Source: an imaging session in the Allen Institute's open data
# Inhibitory neurons in visual cortex keep signalling the position of a motionless pattern

When the stripes on a screen rotate, the inhibitory neurons of a mouse's primary visual cortex respond together, and within two seconds their average activity is back near where it started. The circuit seems to have lost interest. In the mouse described here it had not. Beneath the flat average, some cells stayed high and others low, according to where the light and dark bars lay. This arrangement appeared within a second and was undiminished after twenty. It even formed a rough map across the cortex, and among the deepest cells the map turned when the bars turned.

The same cells also followed the animal's own behaviour. A mistaken lick brought a surge as large as the response to a detected change, and restless movement most strongly drove cells that barely responded to the changes. The average level of inhibitory activity therefore said little about the screen. Which cells were active said a great deal.

## The circuit and the task

Cortical inhibitory neurons come in several families. Parvalbumin cells inhibit the cell bodies of excitatory neurons, and somatostatin cells inhibit their dendrites. VIP cells mainly inhibit other inhibitory cells, and neurogliaform cells spread slow inhibition through the uppermost layers. In this four-month-old female, a calcium indicator was targeted to all inhibitory families at once, so any family name given to a cell below is a guess.

The recording followed 471 cells for an hour in a column 400 micrometres wide, at eight depths, about nine times a second. The superficial cells lay 28 to 78 micrometres down, roughly in layer 1. The middle cells lay at 120 to 200 micrometres, and the deep cells at 236 to 296, roughly the lower part of layer 2/3. Activity is given as a percentage of each cell's baseline fluorescence, which is a slow proxy for firing. No measurements of the pupil or of eye position were available.

The mouse was in the first stage of learning to report visual changes by licking for water. At this stage a grating of broad bars stands still on the screen, without the blank gaps added later in training (Garrett and colleagues, 2020). It switched between vertical and horizontal 278 times, 15 of them with free water, staying for a median of 9.5 seconds and at most 57. Each orientation came in two versions half a turn apart. The versions had the same orientation and presumably differed in where the light and dark bars fell, so they are called the first and second positions here.

For 33 minutes the mouse worked well, catching 102 of 111 changes with a median reaction time of 0.35 seconds. She licked on only 2 of 20 sham changes, when the grating stayed the same, although she was impulsive and cut short 70% of trials by licking early, which postponed the next change. Then, having earned about a millilitre of water, she largely stopped, and caught only 24 of the remaining 152 changes.

## A brief burst, then a lasting pattern

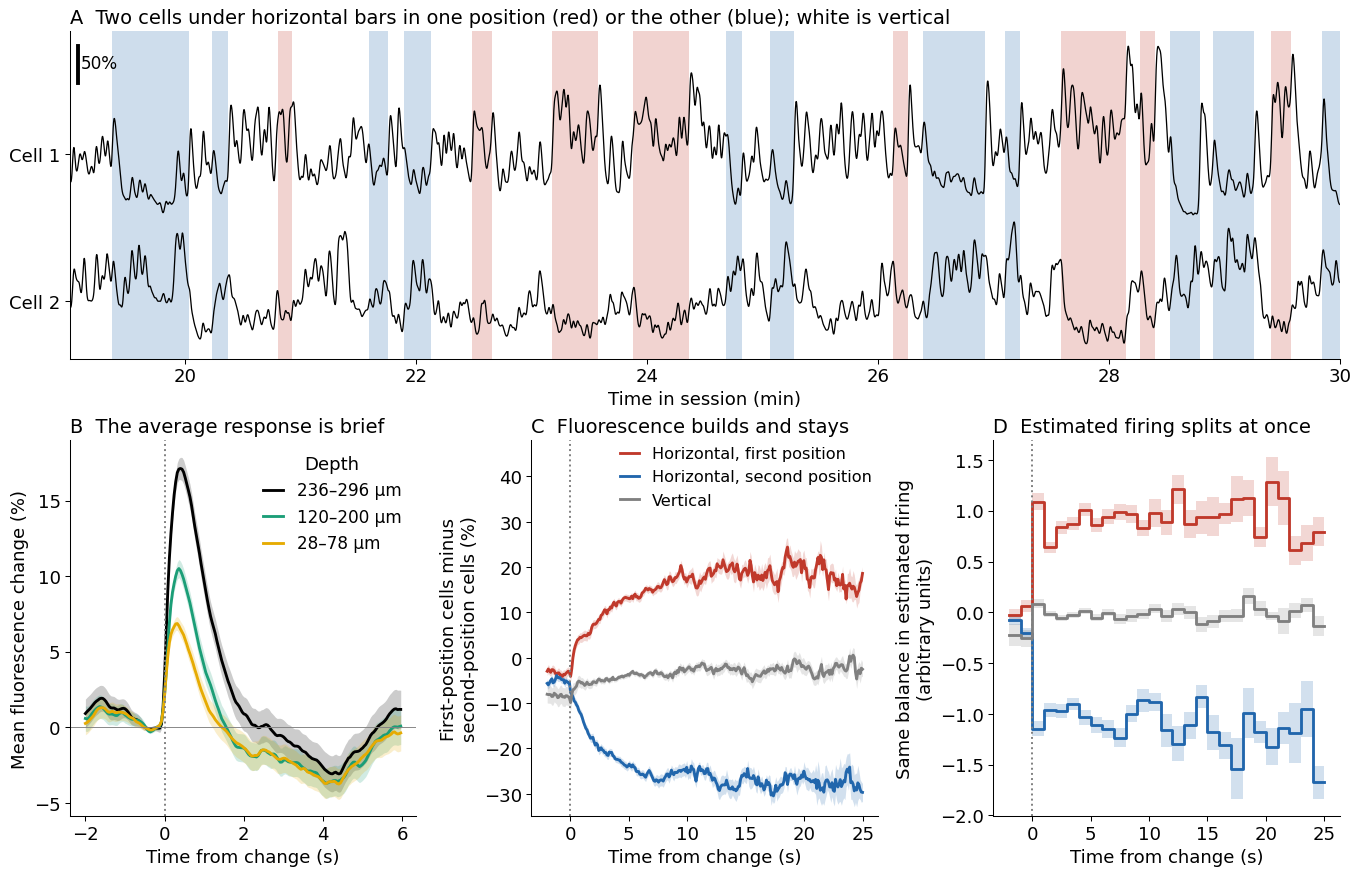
Each change set off a burst (panel B; shading around curves is the standard error). It excited 80% of the cells and suppressed 7%, while sham changes reliably moved none. The average signal reached half its height in about a tenth of a second, peaked near 0.4 seconds and had halved again by one second. Part of this came with the mouse's answer, since changes without a lick excited 60%. The burst was strongest at depth, with or without a lick. Overall it recruited 94% of deep cells, with a median rise of 13%, against 62% of superficial cells, with a median rise of 4%. This fits a drive ascending from layer 4, the main recipient of visual input from the thalamus, though the mix of families also changes with depth.

Cells joined the burst in a repeatable order, spread over about one imaging frame. Among the 205 clearest responders, the middle half reached half their peak between 0.07 and 0.17 seconds, and a cell's rank held from one set of trials to another (correlation 0.77). Depth did not predict that rank, so no wave climbing through the layers was visible at this sampling speed.

What followed the burst was less expected. From three seconds after a change until the next one, 246 cells, or 52%, distinguished the two positions of the horizontal bars (panel A shows two of the clearest). Of these, 144 preferred the first position and 102 the second, with a median difference of 12% of baseline. The opposing preferences almost cancelled in the average, which did, however, run about 5 percentage points higher under horizontal than under vertical bars. Selective cells made up 34% of the superficial population and 65% of the deep one. A smaller share, 25% of all cells, distinguished the two vertical positions.

The pattern did not fade (panel C). Take the balance between deep cells preferring one horizontal position and those preferring the other, with preferences established on separate trials. The two positions pushed this balance apart by 13 points during the burst, by 30 at two to three seconds and by 44 at seven to ten seconds. In the 16 presentations that early licks prolonged beyond twenty seconds, the gap was still 47 points. Once the grating changed, it halved within a second and was nearly gone in four.

Most of the slow rise is probably calcium accumulating during steady firing. The rise roughly mirrored the fall, and firing estimated from the fluorescence showed the full gap within the first second (panel D). Accumulation cannot keep a signal up for twenty seconds without continuing drive, however, given how quickly that signal fell afterwards.

One second of population activity, taken just before the next change, identified which of the four gratings was showing on 95% of held-out presentations. Knowing only the orientation would give 50%. The cells' horizontal preferences were much the same before and after the mouse stopped working (correlation 0.85), and they survived the removal of all periods of sustained movement.

Parvalbumin cells are known to be broadly tuned to orientation, though neighbours differ in what they prefer (Znamenskiy and colleagues, 2024). A cell can be indifferent to the angle of a bar and still care whether a light or a dark region covers its receptive field. The likely source of the pattern is continuing input from excitatory neurons that signal local brightness or edges, perhaps refreshed by small eye movements.

## The bars leave a map in the tissue

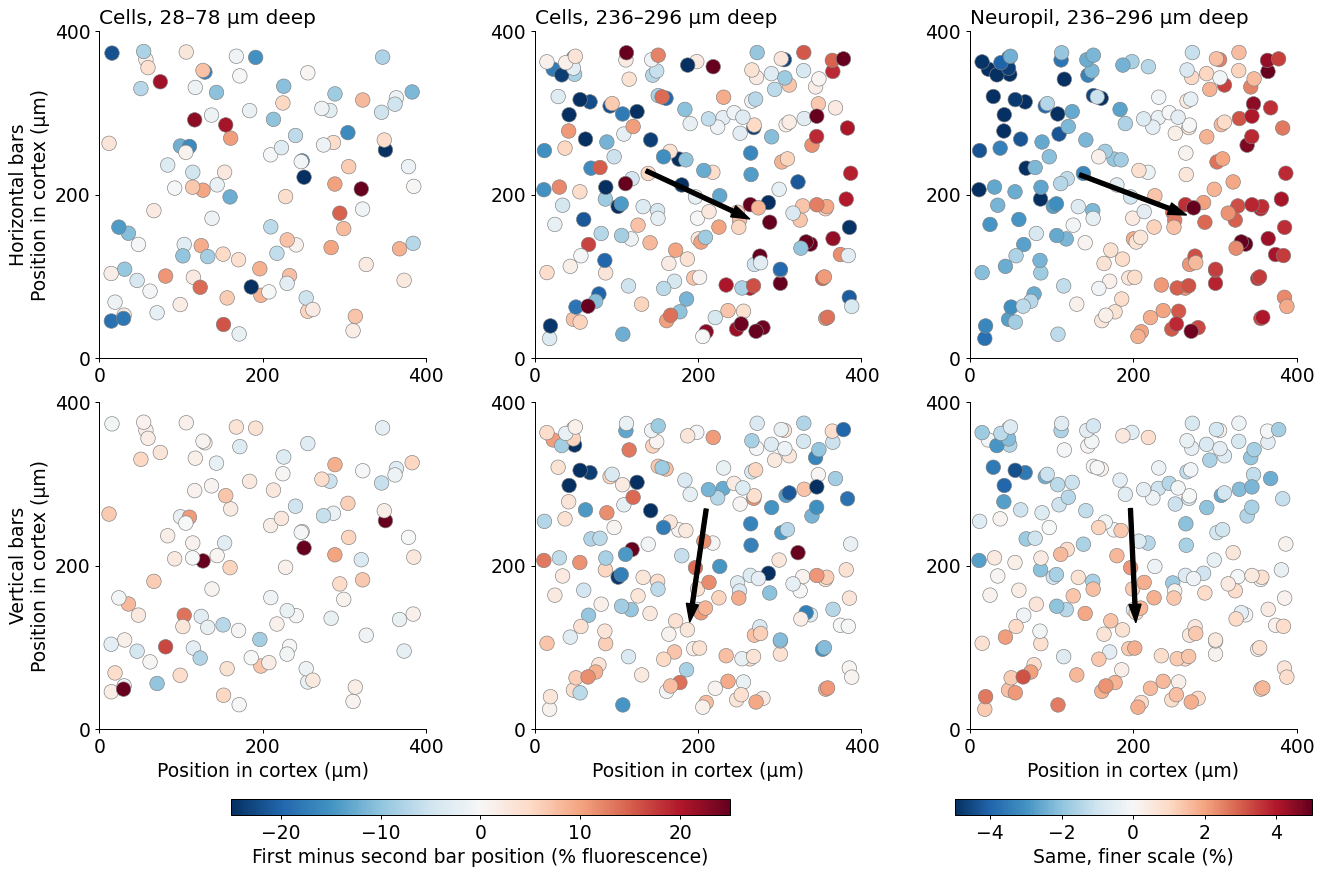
Each dot above is a cell, or the tissue around it, coloured by the bar position it preferred. Arrows show the direction in which preference shifted. Among deep cells selective for the horizontal bars, 43 of 52 on one side of the column preferred the first position. On the opposite side, about 230 micrometres away, 30 of 41 preferred the second.

The trend was loose among cell bodies, where preference correlated with location at 0.35, a value that shuffled locations essentially never reached. The correlation was 0.93 in the neuropil, the mesh of inhibitory axons and dendrites between the cells, which pools many neurons and so is smooth by nature. The middle cells shared the gradient. The superficial cells showed none that could be told from chance, and the very deepest plane, taken alone, also fell short.

Vertical bars produced a gradient about a third as steep, with a correlation of 0.24 in deep cells and 0.65 in neuropil. It came from the two deepest planes and was absent among cells at 120 to 236 micrometres. It ran in a different direction, 73 degrees from the first (95% interval, 32 to 115). A turn of about a right angle is what the cortex's orderly map of visual space predicts if the activity traces the bars themselves.

Stray light from the neuropil does not explain the cells' preferences. The difference in selective deep cells was typically almost four times that in their surroundings. Subtracting the surroundings in full still left 239 selective cells, although it cut the share joining the burst to 65%. Moreover, 27% of selective deep cells preferred the opposite position to the tissue around them, which a local change in blood flow could hardly produce.

Mouse visual cortex contains patches dominated by responses to light or to dark (Tring, Duan and Ringach, 2022). An inhibitory cell sampling its excitatory neighbours would inherit a bias from both its patch and its place in the visual map. That could give a smooth average with much scatter among individuals. If so, a still scene is met by a matching landscape of inhibition, which might help cancel unchanging input. That function is a guess, since excitatory cells were not recorded.

## Movement favours different cells

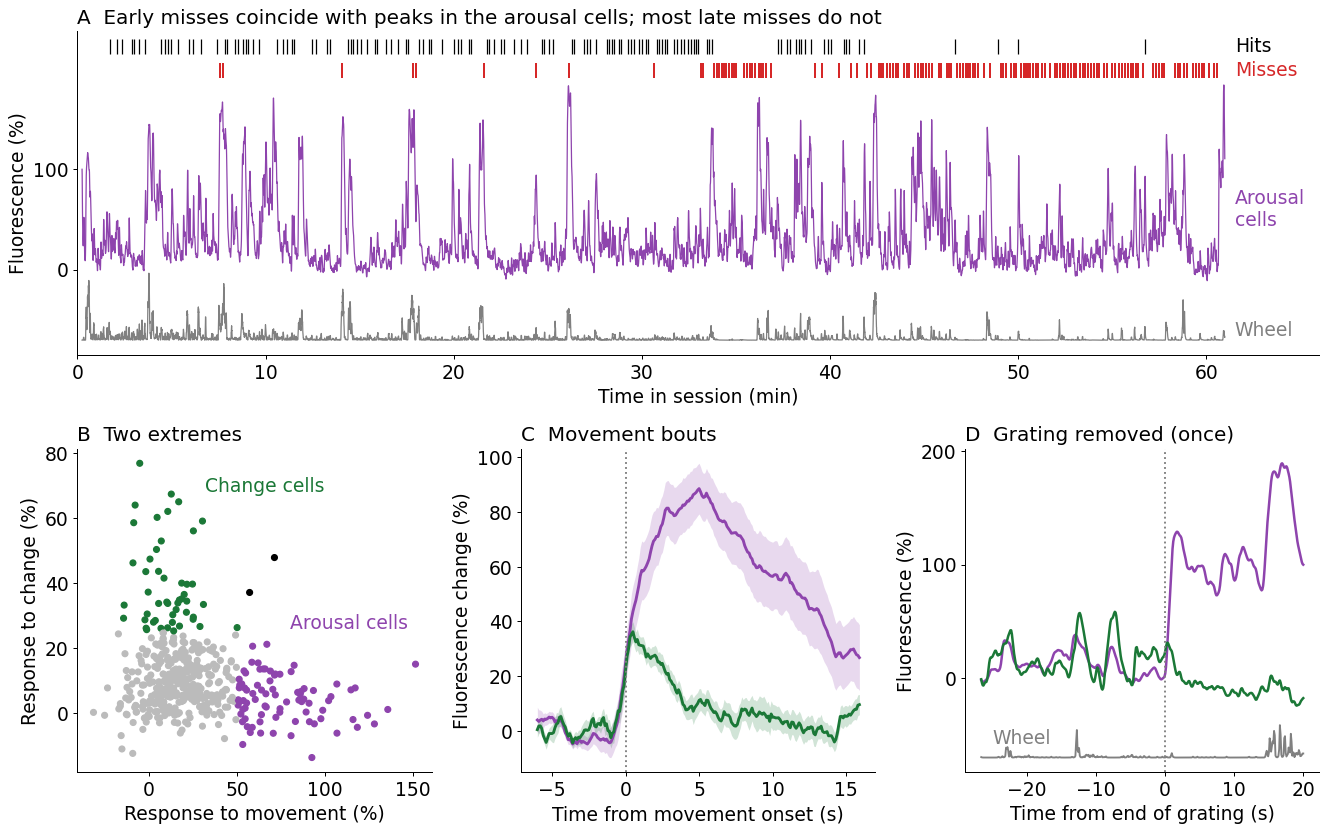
This mouse never really ran. She shuffled and rocked the wheel in 21 bouts, typically nine seconds long, with net speeds below 3 centimetres a second. Even so, the bouts excited 69% of cells and suppressed 4%. Ten bouts with almost no net progress drove the most responsive cells as hard as the rest did, which points to arousal or effort more than travel.

The strongest responders to movement and to visual change were nearly separate sets (panel B). Eighty-four cells rose by more than 50% during bouts; call them arousal cells, remembering that arousal is inferred here from movement. Fifty-one rose by more than 25% after a change; call them change cells. Only two belonged to both sets, where nine would be expected by chance. These are the extremes of a continuous population, and most cells responded modestly to both events.

The two sets kept different time (panel C). Change cells jumped by 35% in the first half second of a bout and were down to 8% by five seconds. Arousal cells were then just reaching their peak of 86%, yet a grating change moved them by only 5%. The sets also lay at different depths. Arousal cells made up a quarter of the population between 78 and 236 micrometres but only 7% below that. Change cells were 16% of the deep population and 3% of the superficial one.

One event separated them sharply. When the grating was removed at the end of the task, with the wheel almost still, 81 of the 84 arousal cells rose, by 92% of baseline on average, and 41 of the 51 change cells fell (panel D). The remaining cells rose by 27% on average. VIP cells are known to be excited by locomotion and suppressed by high-contrast gratings, with somatostatin cells showing the complementary contrast preference (Millman and colleagues, 2020). Many arousal cells may therefore be VIP cells, held down for an hour by the bars. But this happened once, and surprise could also explain it. The same cells were not steadily high before the first grating appeared. Movement alone cannot identify them either, since locomotion excites all three major families during visual stimulation (Pakan and colleagues, 2016).

High activity also accompanied the mouse's lapses (panel A). While she was working, she missed 5 of the 9 changes that fell within a movement bout and only 4 of the other 102. In the two seconds before these rare misses the arousal cells stood at a median of 123% above baseline, against 16% before hits. Before the many misses late in the session they stood at only 22%. There seem to have been two ways to fail, one agitated and one quiet. The early misses are few, and the other inhibitory cells predicted them about as well as the arousal cells did, as, nearly, did the wheel. The whole population probably reports a state in which the mouse is busy with something else, and nothing here shows that it causes the error.

## A mistaken lick comes with a surge of its own

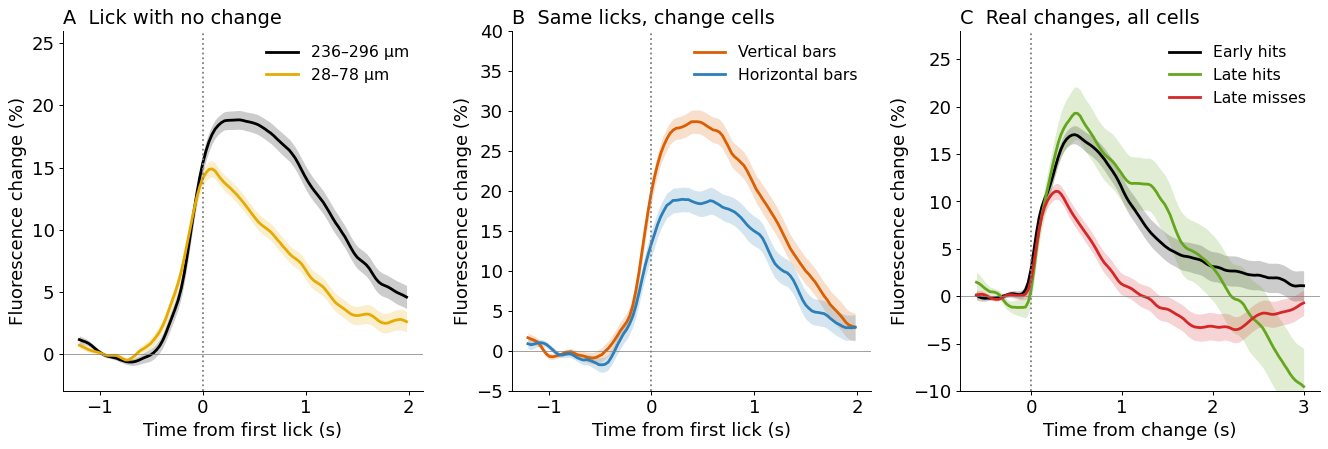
On 199 occasions the mouse began licking after a pause, with no change on the screen for at least four seconds. These licks were accompanied by a rise in 96% of cells (panel A). The rise averaged 15% from the lull that preceded it, the same as the response to a real change during that part of the session, when changes nearly always drew a lick too. It was under way about 0.3 seconds before the tongue touched the spout, slightly ahead of any twitch of the wheel, and it was nearly as large when the wheel barely moved. Superficial cells, which responded weakly to real changes, took a full part.

The surge did not mimic a switch of grating. The lasting pattern still named the orientation actually on the screen at 98% of the licks, and it held over the next two seconds, by which time a real change had usually overturned it. Nor did the surge require licking. Similar surges arose between changes about 13 times a minute, both while the mouse worked and after she had given up. While she worked, 59% came with a lick, against 26% of comparable moments. Once she had stopped, only 2% did. One reading is that the cortex receives recurring pulses of arousal, and that a thirsty novice tends to lick when one arrives.

Part of the surge may be visual after all. At mistaken licks, change cells rose by 27% if the bars were vertical and by 18% if they were horizontal (panel B; 95% interval for the difference, 4.5 to 13 points). They had no such bias for real changes, which gave 38% and 41%. Cells outside the two extreme groups rose by 15% under either orientation.

Head-fixed mice make mostly horizontal eye movements, coupled to attempted head movements (Zahler and colleagues, 2021), and visual cortex sums the resulting image shift with a non-visual signal from the thalamus (Miura and Scanziani, 2022). A sideways glance sweeps vertical bars across the retina but slides along horizontal ones. That would explain the extra response. In agreement, the signal for vertical position was half as strong while the mouse worked as afterwards, whereas the horizontal signal was unchanged.

Two results count against a simple version of this account. The vertical signal was weak mainly in the first 17 minutes and had largely recovered while she was still licking. She also licked in error equally often under both orientations, about 12 times a minute, so the extra response does not seem to have fooled her. Without measurements of the eyes, the explanation remains a hypothesis.

## The picture outlasts the mouse's interest

When the mouse stopped answering, the first part of the visual response hardly changed (panel C of the last figure). Between 0.05 and 0.15 seconds after a change, the population rose by 8% on early hits and 7% on late misses. The change cells lost a little, going from 20% to 17%. The large difference came later. Between 0.5 and 1.5 seconds, the population stood 11% above its starting level on early hits and only 2% above on late misses.

Late hits, most of them before minute 42, restored the later response in full, to 14%, while misses in those same minutes gave 3%. Fading of the indicator or drift of the tissue therefore cannot account for its loss. Its timing and size suggest that it is largely the surge that accompanies any lick, perhaps with a contribution from reward, added to the visual burst. Meanwhile the lasting pattern stayed easy to read. It identified the grating on 90% of presentations while the mouse worked and on 99% afterwards, though most of that gain came before she stopped, as the vertical signal strengthened.

In this one animal, early in training, the inhibitory population combined a quick announcement that something had changed, a continuing report of where the bars lay, and a broad signal tied to action and arousal. When she gave up, the first two remained, and the surges went on without licks. The inhibitory cells of her visual cortex described the screen as accurately as ever. A reasonable guess is that her thirst had eased, and that what changed lay in the circuits that turn seeing into licking.

